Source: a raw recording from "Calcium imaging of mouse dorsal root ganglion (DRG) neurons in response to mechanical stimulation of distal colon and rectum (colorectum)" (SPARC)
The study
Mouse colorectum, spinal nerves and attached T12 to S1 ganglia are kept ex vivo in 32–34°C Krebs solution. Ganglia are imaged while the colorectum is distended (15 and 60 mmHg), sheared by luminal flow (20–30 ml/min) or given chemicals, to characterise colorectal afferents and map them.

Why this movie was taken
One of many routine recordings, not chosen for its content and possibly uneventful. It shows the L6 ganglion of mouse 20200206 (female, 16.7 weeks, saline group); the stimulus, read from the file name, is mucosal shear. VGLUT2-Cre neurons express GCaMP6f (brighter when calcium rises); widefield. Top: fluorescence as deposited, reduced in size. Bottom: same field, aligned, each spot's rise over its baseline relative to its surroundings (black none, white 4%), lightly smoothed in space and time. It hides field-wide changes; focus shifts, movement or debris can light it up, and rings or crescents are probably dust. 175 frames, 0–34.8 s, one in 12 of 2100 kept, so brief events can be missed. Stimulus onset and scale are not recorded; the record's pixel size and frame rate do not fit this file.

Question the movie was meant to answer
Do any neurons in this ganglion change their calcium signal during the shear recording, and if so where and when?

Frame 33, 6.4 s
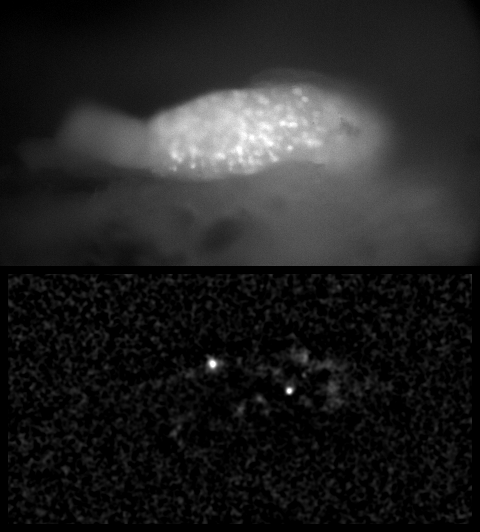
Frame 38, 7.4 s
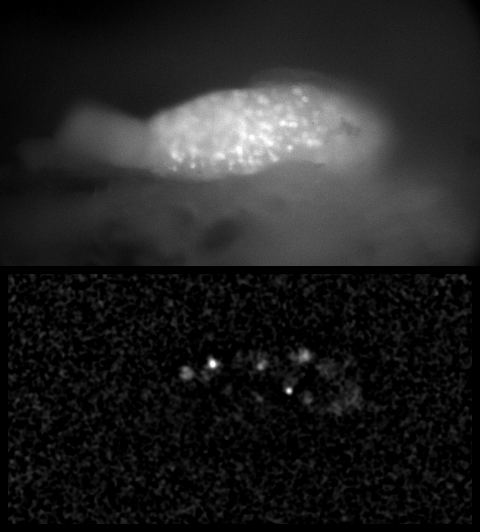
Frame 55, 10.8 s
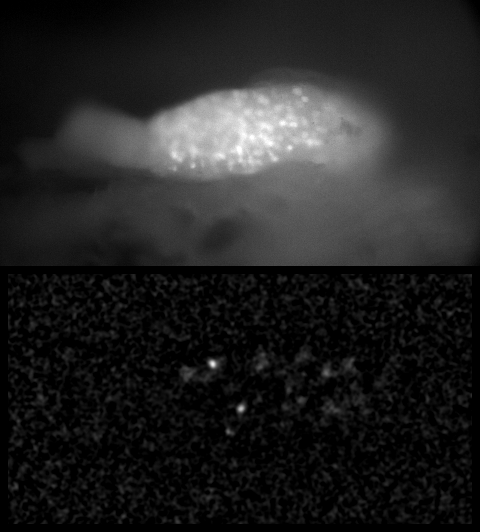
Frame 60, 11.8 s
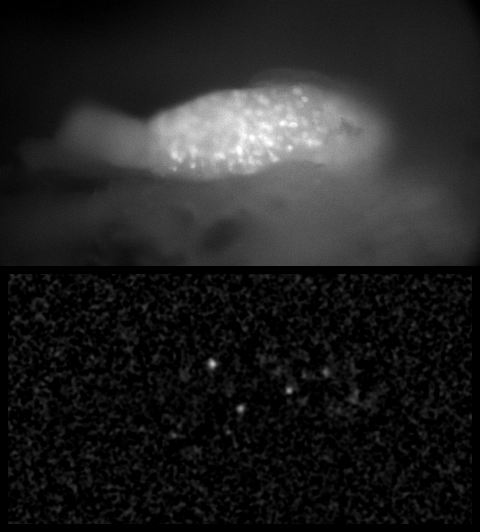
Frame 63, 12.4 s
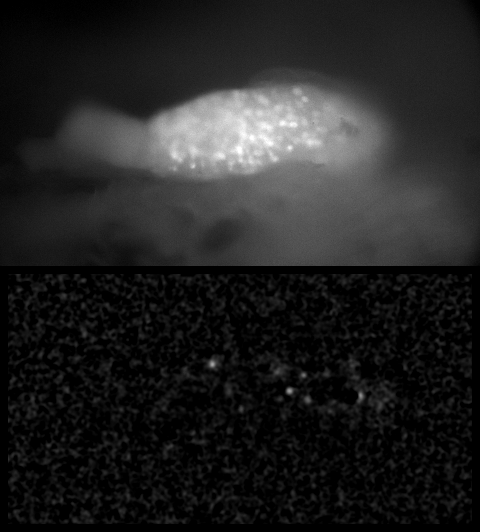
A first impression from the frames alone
Marginal sites gain calcium nearly together, apparently in order from the far end toward the nerve, then fade while flow probably continues. Seen: the site farthest from the nerve emerges first at 6.2–6.8 s, then the one between it and the strong cell, then the nerve-side one by about 7.0 s. All peak near 7.8–8.4 s and have largely faded by 13.8 s. Established: afferents differ in threshold, adaptation and conduction delay. Inference: rapidly adapting mucosal afferents recruited as flow builds would give a staggered onset and early fade. A tilt sweeping across the ganglion could give the same order. The stimulus time is not recorded.

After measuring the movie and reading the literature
Gut-sensing neurons brighten; nerve-side ones slightly later
In a mouse ganglion wired to the colon, several spots that are probably nerve cells brightened within about half a second, probably when fluid began to flow; the claimed three-step order fails because the middle spot began first, although nerve-side spots often lagged slightly.

Neurons serving the colon are a small minority in the L6 ganglion. The first reader saw three margin sites brighten from the far end toward the nerve, and read staggered, rapidly adapting recruitment.

What could not be tested comes first: no flow log, no calcium-independent channel, no full-rate stack, and only one ganglion of one mouse. Cause is therefore inference.

The brightening is seen at 3 of 3 sites in raw fluorescence: far (A) 3.0%, middle (B) 4.7%, nerve-side (C) 1.95%, against a near-side 99th percentile of 1.35%. C is below the whole-ganglion 99th percentile, 2.3%. Movement was at most 0.04 px, and motion regression leaves all three. The display did not create them, though widefield blur may merge cells.

The three-step order does not hold here. B starts at about 4.9 s, with the largest pre-event rise of any tested spot, and fluctuates to the end rather than fading. A and the far region rise together at 6.2-6.4 s. C lags by about 0.4 s in half-rise, which an injection test shows is measurable. By half-rise the order is nominally A, B, C, but B's interval contains A's value.

All five other movies opened show an abrupt first far-end rise at 5-7 s. Evidence for the reader: both other shear files give the nominal order A, B, C. Evidence against: in lyr2_3 B and C vanish after motion regression, and in lyr0_3 they are too weak to order. A coarser version survives better: the nerve-side half lags the far half by 0.14-0.32 s in 3 of 4 testable other movies and not in the fourth. Neighbouring blocks share light, so this is suggestive only. C's fitted onset matches A's in 3 of 3 distension files, which favours slower rise over a travelling wave.

Fading during flow is partly supported. A and C return to baseline by about 11 s. A late far-region fall at 28-30 s in main and lyr2_3 suggests flow continued until then; lyr0_3 is mixed. But A stays raised for many seconds in lyr2_3, so rapid adaptation is not a stable label.

Best explanation: ordinary stimulus-linked colorectal afferents, partly out of focus, beside one cell already active. The nearest paper, PMC6513768, reports shear- and distension-sensitive L6 neurons and their positions; differing adaptation to distension is known. All that may be new is a sub-second far-before-near lag, unproven.

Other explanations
1. Tilt, movement or focus: about 5% as main cause in this movie. Against: <=0.04 px shift and regression keeps all three. For: rim brightening at frames 34-35, C on a steep edge, and C and B rises in lyr2_3 that vanish on regression.
2. Real far-to-near recruitment across the ganglion: about 20%. For: nerve-side half later in 3 of 4 testable other movies, also with steep-edge blocks removed; block correlation with position rho -0.70 in lyr0_2, -0.30 in lyr2_3. Against: rho -0.15 (p 0.12) in lyr0_3 and 0.11 in lyr2_2; within the far end no gradient in 4 of 5 testable files; B first in main.
3. Conduction delay alone: about 5%. Several hundred ms would need very slow fibres (established knowledge), and C's fitted onset is not late in distension files.
4. Purely mucosal rapidly adapting afferents: about 15%. Against: A and C also rise in probable distension files; A is sustained in lyr2_3.
5. Scattered light from a few cells outside the focal plane sets the breadth, and perhaps the shared timing, of A and the far glow: about 60% as contributor. For: A and C patches are not sharply outlined somata in this plane.

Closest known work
Nearest: PMC6513768 (opened). Same: laboratory, preparation, stimuli, several focal planes 50 um apart, L6 somata responding to shear and/or distension; mucosal, LT-muscular and muscular-mucosal somata widespread, HT-muscular caudal. Differs: no onset order or adaptation time course in passages read; word search for adapt, conduction, delay, phasic, 'order of' gave no match.
PMC7991386 (opened): same method and classes, example traces per caption; no order.
PMC6288476 (review, opened at 'adapt'): pelvic muscular afferents adapt more slowly to maintained distension than splanchnic ones; distension, not shear.
PMC3791392 (opening of abstract only): stretch-activated afferent endings in mouse colon; not shear, not somata.
Left as new: at most a sub-second far-before-near lag in one ganglion, unproven.

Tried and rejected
My first version said none of the other movies shows the order; a check has the nominal order in both other shear files, so I reran it with motion regression and narrowed the claim. Its remark that lyr2_2's steps match 5-s pressure steps is withdrawn: the rises there start at about 7, 13.5 and 20 s and the time base is uncertain.
Display and excerpting: the panel's high-pass, clipping and smoothing can blur onset and make B seem to start late, but the raw top panel has the rises, so it did not create them. Widefield projection can merge cells in A and the far glow. Keeping 1 frame in 12 (0.2 s) can alias onsets, so lags near 0.1 s are untestable. The top panel is reduced 8-bit.
Saturation 0.02% of pixels, none in A-C; no repeated frames. Lag estimator checked by injection; at 1 s it under-reads (7.30 instead of about 7.35 s, range 6.94-7.42). The D site (289,124) also has a high pre-event value (99.7th percentile). F fits slightly earlier than A (6.06, 5.7-6.2).

